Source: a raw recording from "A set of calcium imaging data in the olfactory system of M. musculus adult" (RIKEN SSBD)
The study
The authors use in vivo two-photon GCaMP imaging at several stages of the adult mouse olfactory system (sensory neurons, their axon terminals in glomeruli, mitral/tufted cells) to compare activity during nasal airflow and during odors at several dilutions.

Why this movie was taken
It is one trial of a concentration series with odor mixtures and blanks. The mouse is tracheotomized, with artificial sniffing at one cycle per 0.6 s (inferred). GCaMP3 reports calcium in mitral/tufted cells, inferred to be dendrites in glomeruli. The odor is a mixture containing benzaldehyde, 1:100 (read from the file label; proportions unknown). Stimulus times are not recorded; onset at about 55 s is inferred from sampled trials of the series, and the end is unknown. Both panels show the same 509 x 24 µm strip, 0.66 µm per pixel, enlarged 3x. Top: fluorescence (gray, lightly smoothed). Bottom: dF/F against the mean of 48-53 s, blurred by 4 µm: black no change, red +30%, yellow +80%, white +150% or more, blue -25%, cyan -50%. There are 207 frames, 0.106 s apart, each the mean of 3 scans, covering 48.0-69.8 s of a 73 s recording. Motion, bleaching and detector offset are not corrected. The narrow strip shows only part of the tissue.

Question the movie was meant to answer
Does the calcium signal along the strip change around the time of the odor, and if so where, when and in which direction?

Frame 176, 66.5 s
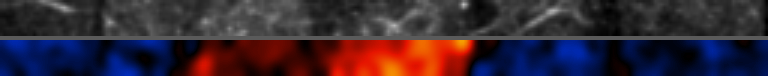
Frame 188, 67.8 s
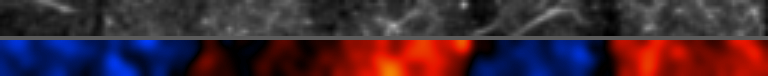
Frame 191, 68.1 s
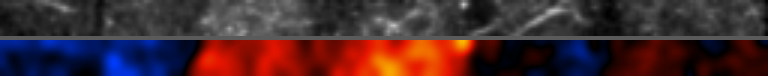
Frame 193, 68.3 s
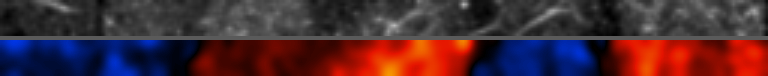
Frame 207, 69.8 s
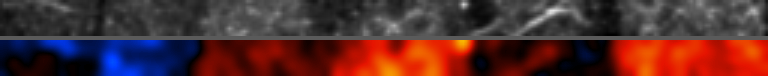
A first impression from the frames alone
A strongly excited glomerulus goes silent, then returns about 12 s after onset as sniff-paced pulses that grow and arrive late in the cycle. Seen: far-end calcium reaches about 90%, loses its rhythm and lies 5-13% below its mean from about 59 to 67 s, then pulses at about 8, 22, 26, 40 and 50%. The pulses exceed its pre-odor swings of 5-12% and come about 0.25 s later in the cycle. Inference: release of airflow drive from inhibition predicts a return to the old size and phase, so it does not suffice. The odor may re-sensitize or potentiate airflow input, a lagging rebound circuit may be engaged, or residual odor may fall back into the effective range of a high-affinity receptor that had been desensitized or in depolarization block. The last idea would explain first in, first silent and late return in one patch, and it predicts a return time that depends on concentration.

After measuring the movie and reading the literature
A silenced smell unit returns off-beat after odor
In one trial in one mouse, a smell-processing unit that a strong odor first excited and then silenced stayed quiet for about 7 seconds and came back with growing pulses almost half a sniff cycle off its normal beat; the cause is untested.

This is one event in one trial, and its cause is untested. No other trial or dose of the mixture could be opened, no sensory-axon signal or odor record exists here, and the movie stops before the return ends.

What is seen is firm. The far glomerulus is the first patch excited (55.4 s, peak +94%) and falls to baseline by 59.0 s while A and B are still strongly active. It then loses its sniff rhythm (0.001-0.003 against 0.047 before odor). Odor end is inferred at about 61-61.5 s from joint changes across patches in four trials. Pulses restart at 66.0 s and reach +51% at 69.6 s. They lie 0.40-0.47 cycle late, in all 14 sub-tiles and in the gray panel. A shift this large occurs in 0 of 318 no-odor windows, and changing the assumed sniff frequency leaves the difference from neighbours at 0.43-0.44 cycle. Averaging, excerpting, color scaling and drift cannot make it.

Two comparisons bear on cause. In 2 of 2 dilute valeraldehyde trials the same patch has enlarged post-odor pulses at normal phase, so release of airflow drive alone does not predict a shift, although those trials used another odor and no silencing. And B, early during strong odor, flips to +0.43 to +0.47 at the inferred odor end and fades there in 2 of 2 strong trials. The far glomerulus returns at that same phase. I therefore favor, at about 0.45, odor left in the nose driving a sensitive glomerulus that had been over-driven.

Several results go against a broad version. A, C, D and E show no late post-odor phase in 0 of 8 strong-odor patch-trials. A, also excited and then suppressed, resumes at normal phase in 2 of 2. The far patch itself, after strong valeraldehyde, has no late tail and only a faint rise near normal phase. Late phase is thus not a general sign of lingering odor, and a bulb-circuit cause keeps about 0.30.

The nearest opened paper, the review PMC8369031, expects sensitive sensory neurons to signal the onset and then fall silent, with adaptation of up to 6-10 s in vitro. Left as new is the delayed, off-beat return in vivo. The likely source paper (Iwata 2017) and Lecoq 2009 could not be read, so either may already show it.

Verdict: a real event, well measured once; a new case of a known kind; mechanism open. The deciding tests are repeat trials and lower doses of this mixture, sensory-axon imaging of the same glomerulus, and an odor sensor at the nose.

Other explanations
- Bulb circuit: long-lasting inhibition silences F and a late-phase input or lagging excitatory loop shows when it wanes: about 0.30. For: published inhibition-based non-monotonic responses; late phase confined to B and F. Against: nothing measured here excludes it. Only sensory-axon imaging would separate it from a peripheral block.
- Potentiated or re-sensitized airflow input: about 0.08. Explains size, not a +0.44 shift; 0 of 318 no-odor windows shift by 0.35 or more.
- Release of ordinary airflow drive alone: about 0.05. In 2 of 2 dilute trials this patch has enlarged post-odor pulses at unchanged phase (within 0.03). But these trials used another odor and did not silence F.
- Second odor delivery near 67 s: about 0.06. A and B, both strongly excited by this odor, do not rise (A -0.092 to -0.079, B -0.083 to -0.108 between 66-68 and 68-69.8 s). A very weak delivery is not excluded.
- Motion, focus, bleaching, display, averaging or sniff-clock artefact: about 0.03.
- Remainder: about 0.03.

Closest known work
Nearest opened: PMC8369031, review. Same: sensitive sensory neurons expected to signal the onset and then go silent in strong repeated odor; adaptation up to 6-10 s in vitro. Left as new: one in vivo mitral/tufted glomerulus, silent beyond the inferred odor end, returning with large pulses 0.44 cycle late; not in the passages read.
- Lecoq, Tiret and Charpak 2009 (PMC6666444; tried, not in the open collection; known here only through PMC4585128 and PMC8369031): fast, peripherally mediated glomerular adaptation to strong odor in anesthetized rats. Possibly closer, but whether it shows a post-odor return is unknown to me.
- PMC11908152 (opened, passages): non-monotonic mitral/tufted glomeruli, attributed to inhibition. Differs: the fall with dose is explicitly not rapid adaptation; no delayed return in the passages read.
- PMC3578271 (opened, passages): juxtaglomerular OFF cells. Differs: cell type, transient response at offset.
- PMC4585128 (opened, passages): habituation after 30 s odor, recovery over minutes. Differs: no rebound pulses in the passages read.
- PMC6597857 (opened, passages): varied inhalation-linked latencies. Differs: no silencing and return in the passages read.
- PMC13116878 (opened, passages): airflow-driven glomerular activity; cites Iwata 2017.

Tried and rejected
- Sniff-clock slip or wrong sniff frequency: rejected; the F minus C-E difference stays 0.43-0.44 cycle over 1.664-1.677 Hz.
- Chance phase excursion: 0 of 318 no-odor windows.
- Projection, averaging, excerpting: three-scan averaging leaves about 5.6 samples per sniff, enough for phase, though it slightly shrinks pulses. The dF/F baseline changes size, not timing; the gray panel gives the same phase. The excerpt ends at 69.8 of 73 s, so the return's peak and end are unseen. Color smoothing (4 um) cannot make a patch-wide shift. Focus change along depth is not directly measurable, but in-plane drift in F is under 1 display pixel and a focus change would not invert phase in one patch.
- 'Late phase marks all lingering odor': rejected as a general rule (A, C, D, E 0 of 8).
- A fixed return time after onset, or a fixed silence of about 7 s: not claimed; one return, two odors.
- Dose dependence: not testable.
- Gray-panel dF/F not used for sizes, because its display offset exaggerates change.

